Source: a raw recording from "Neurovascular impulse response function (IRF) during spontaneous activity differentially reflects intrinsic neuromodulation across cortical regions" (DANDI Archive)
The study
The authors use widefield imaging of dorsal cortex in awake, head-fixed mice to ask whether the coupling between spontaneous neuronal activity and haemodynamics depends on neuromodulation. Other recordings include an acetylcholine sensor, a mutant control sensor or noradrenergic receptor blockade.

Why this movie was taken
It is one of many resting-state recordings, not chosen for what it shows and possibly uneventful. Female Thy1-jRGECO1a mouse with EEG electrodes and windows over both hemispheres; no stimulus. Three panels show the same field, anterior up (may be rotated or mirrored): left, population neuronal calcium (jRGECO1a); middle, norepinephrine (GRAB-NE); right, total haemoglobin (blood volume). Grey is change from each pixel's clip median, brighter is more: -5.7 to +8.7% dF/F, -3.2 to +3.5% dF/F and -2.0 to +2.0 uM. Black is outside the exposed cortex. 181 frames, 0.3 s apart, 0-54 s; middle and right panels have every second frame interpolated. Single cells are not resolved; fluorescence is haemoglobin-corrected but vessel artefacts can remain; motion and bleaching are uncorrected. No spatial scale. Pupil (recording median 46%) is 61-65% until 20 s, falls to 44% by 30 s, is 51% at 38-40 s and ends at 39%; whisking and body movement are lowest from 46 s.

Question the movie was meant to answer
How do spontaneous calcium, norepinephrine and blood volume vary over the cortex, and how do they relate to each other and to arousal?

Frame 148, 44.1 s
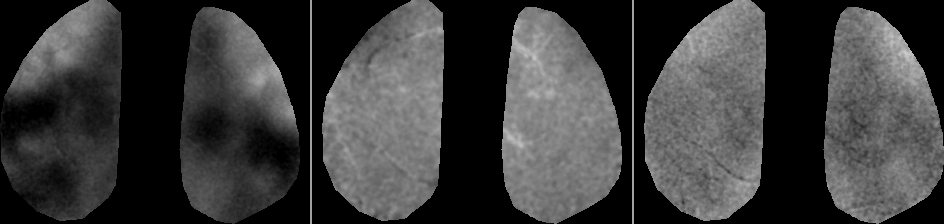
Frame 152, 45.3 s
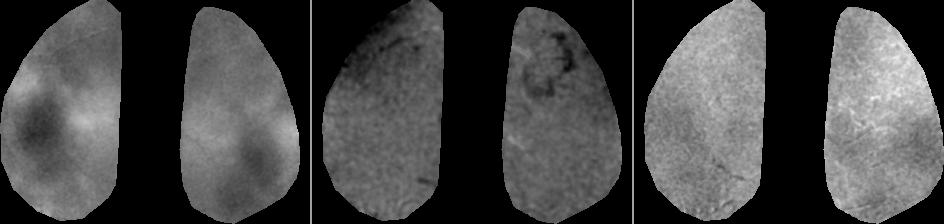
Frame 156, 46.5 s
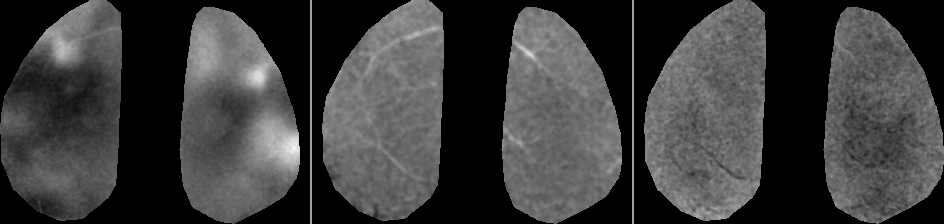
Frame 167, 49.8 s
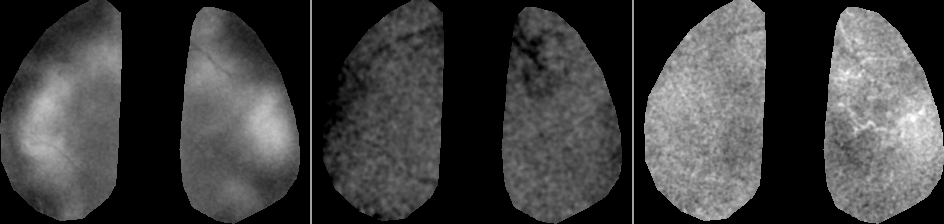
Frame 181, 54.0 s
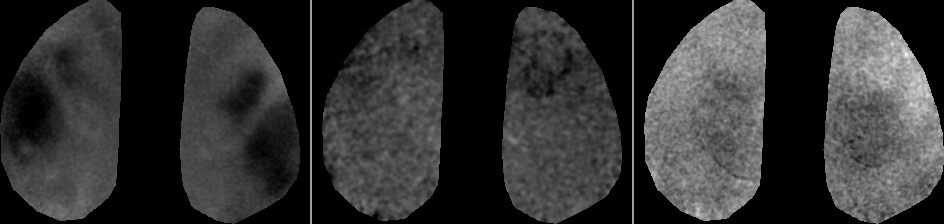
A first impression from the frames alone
Lateral cortex drops into sharply bounded, near-mirror quiet islands while the rest stays active. At 43.2-45.3 s and 52.2-54.0 s, lateral calcium falls deep below its median in discrete zones on both sides while central or anterior cortex stays moderate or active. At 54.0 s each side shows a large lateral island and a smaller island anteromedial to it, separated by a narrow less-suppressed strip. These phases deepen and recur as the pupil shrinks and movement stops. Local down-states are known in quiet wakefulness, but their areal shape, two-island structure and bilateral match are not explained by the background. The mechanism (lost thalamic drive, synchronised inhibition, callosal coupling) is inference. Under-corrected absorption is a real concern because lateral blood volume is raised at 52-54 s, but blood volume lacks the island borders.

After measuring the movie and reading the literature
Matching brief calcium lows in both brain halves
In one quiet mouse, nerve-cell activity in the side regions of both halves of the brain briefly dips in matching patches, but the patches use the same spatial patterns as the rest of its resting activity, and much of their late deepening comes from a slow overall decline.

The first reader saw dark, matching patches in lateral calcium late in the clip. Ten of the 15 frames in its two windows do have more than a tenth of the cortex below -3%, and all ten are mirrored between hemispheres better than mismatched times. At 54.0 s each side shows a large and a small patch.

Several parts weaken. Much of the late deepening belongs to a slow decline: removing a straight line from each pixel leaves 7 of 18 late low frames. That decline could be falling arousal, bleaching or drift; each is possible, and per-pixel median subtraction turns it into late darkness. In the last second the remaining cortex is below its median too. The two-patch outline appears in 5 of 181 frames with varying shapes and merges at a gentler threshold. Only 4 of the 8 other late low frames are mirrored. Edges are not clearly special: their maxima are no greater than those of bright events, though the -3% contour is slightly steeper than the +3% one.

The best reading is that these are brief troughs of ordinary regional resting fluctuations. In 5 of 5 calcium movies, spatial patterns learned without low frames describe low frames about as well as other unseen frames (0.79 against 0.79 here). Places that go low are the most variable and often go high. Fast spatial contrast grows through the clip, which drift cannot give. My earlier point that the last frame mirrors an activation in negative is withdrawn, because ordinary frames find equally good opposites. The link to a small pupil survives detrending in only 2 of 5 movies and not in this one.

Blood is an unlikely cause: its contrast across the patches averages 0.02 uM, and pooled correlation with calcium is weak and of the wrong sign for absorption. The green sensor mostly lacks the patches, but 9 of 28 low frames resemble calcium moderately; crosstalk or real norepinephrine may explain most of that. Symmetry alone does not prove neural origin, since the mutant-sensor movie is also fairly symmetric.

The nearest paper I opened, in the same Thy1-jRGECO1a line, reports bilaterally symmetric resting fluctuations that enlarge at lower arousal, chiefly in anterior lateral frontal cortex (PMC10592480). Barrel cortices are also more coupled in quiet wakefulness, partly through the callosum (PMC8253780). What is left is the outline of single troughs, which is unstable here. The dataset abstract does not mention it and the full paper was not found. Seen: mirrored calcium lows. Untested: down-states, sleep, thalamic or callosal cause. The finding is real but ordinary.

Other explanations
1. Drift or bleaching: explains part of the absolute depth (likely; 18 late low frames become 7 after detrending), though detrending also removes any real arousal decline. It cannot give 0.3-s regional changes or the rise in high-pass contrast.
2. Under-corrected haemoglobin: less than 5% as main cause. Pooled zero-lag calcium-HbT r=0.11 (late 0.17), wrong sign for absorption. Over 28 low frames island-minus-outside HbT averages +0.02 uM (-0.31 to +0.43); it is positive in 18 of 28, the direction absorption would need, but tiny. In the frames listed in a check calcium falls 0.4-4.4% in 0.3 s while HbT changes by at most 0.28 uM. Uncorrected data unavailable; HbT has a 0.6 s sampling with interpolation.
3. Shared fluorescence, motion or illumination artefact: about 5%. Over 28 low frames GRAB island contrast averages -0.08% against -2.93% in calcium. Against me: 7 of 28 have GRAB contrast below -0.2% and 9 of 28 have spatial GRAB-calcium r above 0.3. Red-to-green crosstalk of 3-9% in a similar system or real NE could give most of this, not the -0.66% extreme. The mutant movie has pooled mirror r 0.51, so symmetry alone is not proof of neural origin.
4. A distinct local OFF or local-sleep state: about 12%. The mode test is against it; slightly steeper borders and stronger mirroring in this mouse are for it.
5. NREM onset: not testable without EEG; compatible with the main explanation.

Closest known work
PMC10592480 (opened; Shahsavarani 2023): nearest. Same: Thy1-jRGECO1a, widefield calcium plus haemodynamics, awake mice (5). Bilaterally symmetric fluctuations at rest; lower arousal (smaller pupil) enlarges them, mainly in anterior lateral frontal cortex, which is more bilaterally symmetric at rest than in locomotion and less synchronised with posterior cortex; lateral somatosensory cortex is also named, and thalamocortical or slow-wave-sleep-like activity is suggested. Left as new: only the outline of single troughs, including the two-patch shape, which is brief and not stable here.
PMC8253780 (opened): barrel cortices more correlated in quiet wakefulness than whisking, partly through callosum; electrophysiology, no maps.
PMC5401891 (opened): slow-wave motifs in mice waking from anaesthesia; voltage, active phase; reviews local slow waves in resting wakefulness.
PMC5174115 (opened): review; bilateral slow-wave activity and callosum; cites Mohajerani 2010, 'Mirrored bilateral slow-wave cortical activity... in anesthetized and awake mice' (PMC6632233; could not open, a check, title only).
PMC7758068 (opened): head-fixed mice often fall asleep; more delta and blood volume, higher bilateral correlation in NREM.
PMC11177117 (opened): similar imaging system; 3-9% red-to-green crosstalk.
PMC9876570 (abstract only): neocortical deactivation around awake ripples; possible trigger, untested.

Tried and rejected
Inverse-template argument (r=-0.71): dropped, because ordinary frames have equally good opposites. Haemoglobin: weak correlations at 0-2.4 s lag. Fixed two-island template: poor recurrence. 'Borders no steeper than peaks': true of maxima, not of contour medians, so left open. Low-specific mirroring: this mouse only. Pupil coupling: lost on detrending in main; inconsistent across movies.
Data handling: per-pixel median subtraction makes 'low' relative to this clip, so a slow decline pushes late frames low; linear display with a black floor sharpens the look of patches; calcium taken every third frame without averaging aliases rhythms above 1.7 Hz, so apparent duration and abrupt shape changes are not reliable. The 54 s excerpt ends on the key frame. None of these creates mirrored regional patterns. A last literature search was refused.

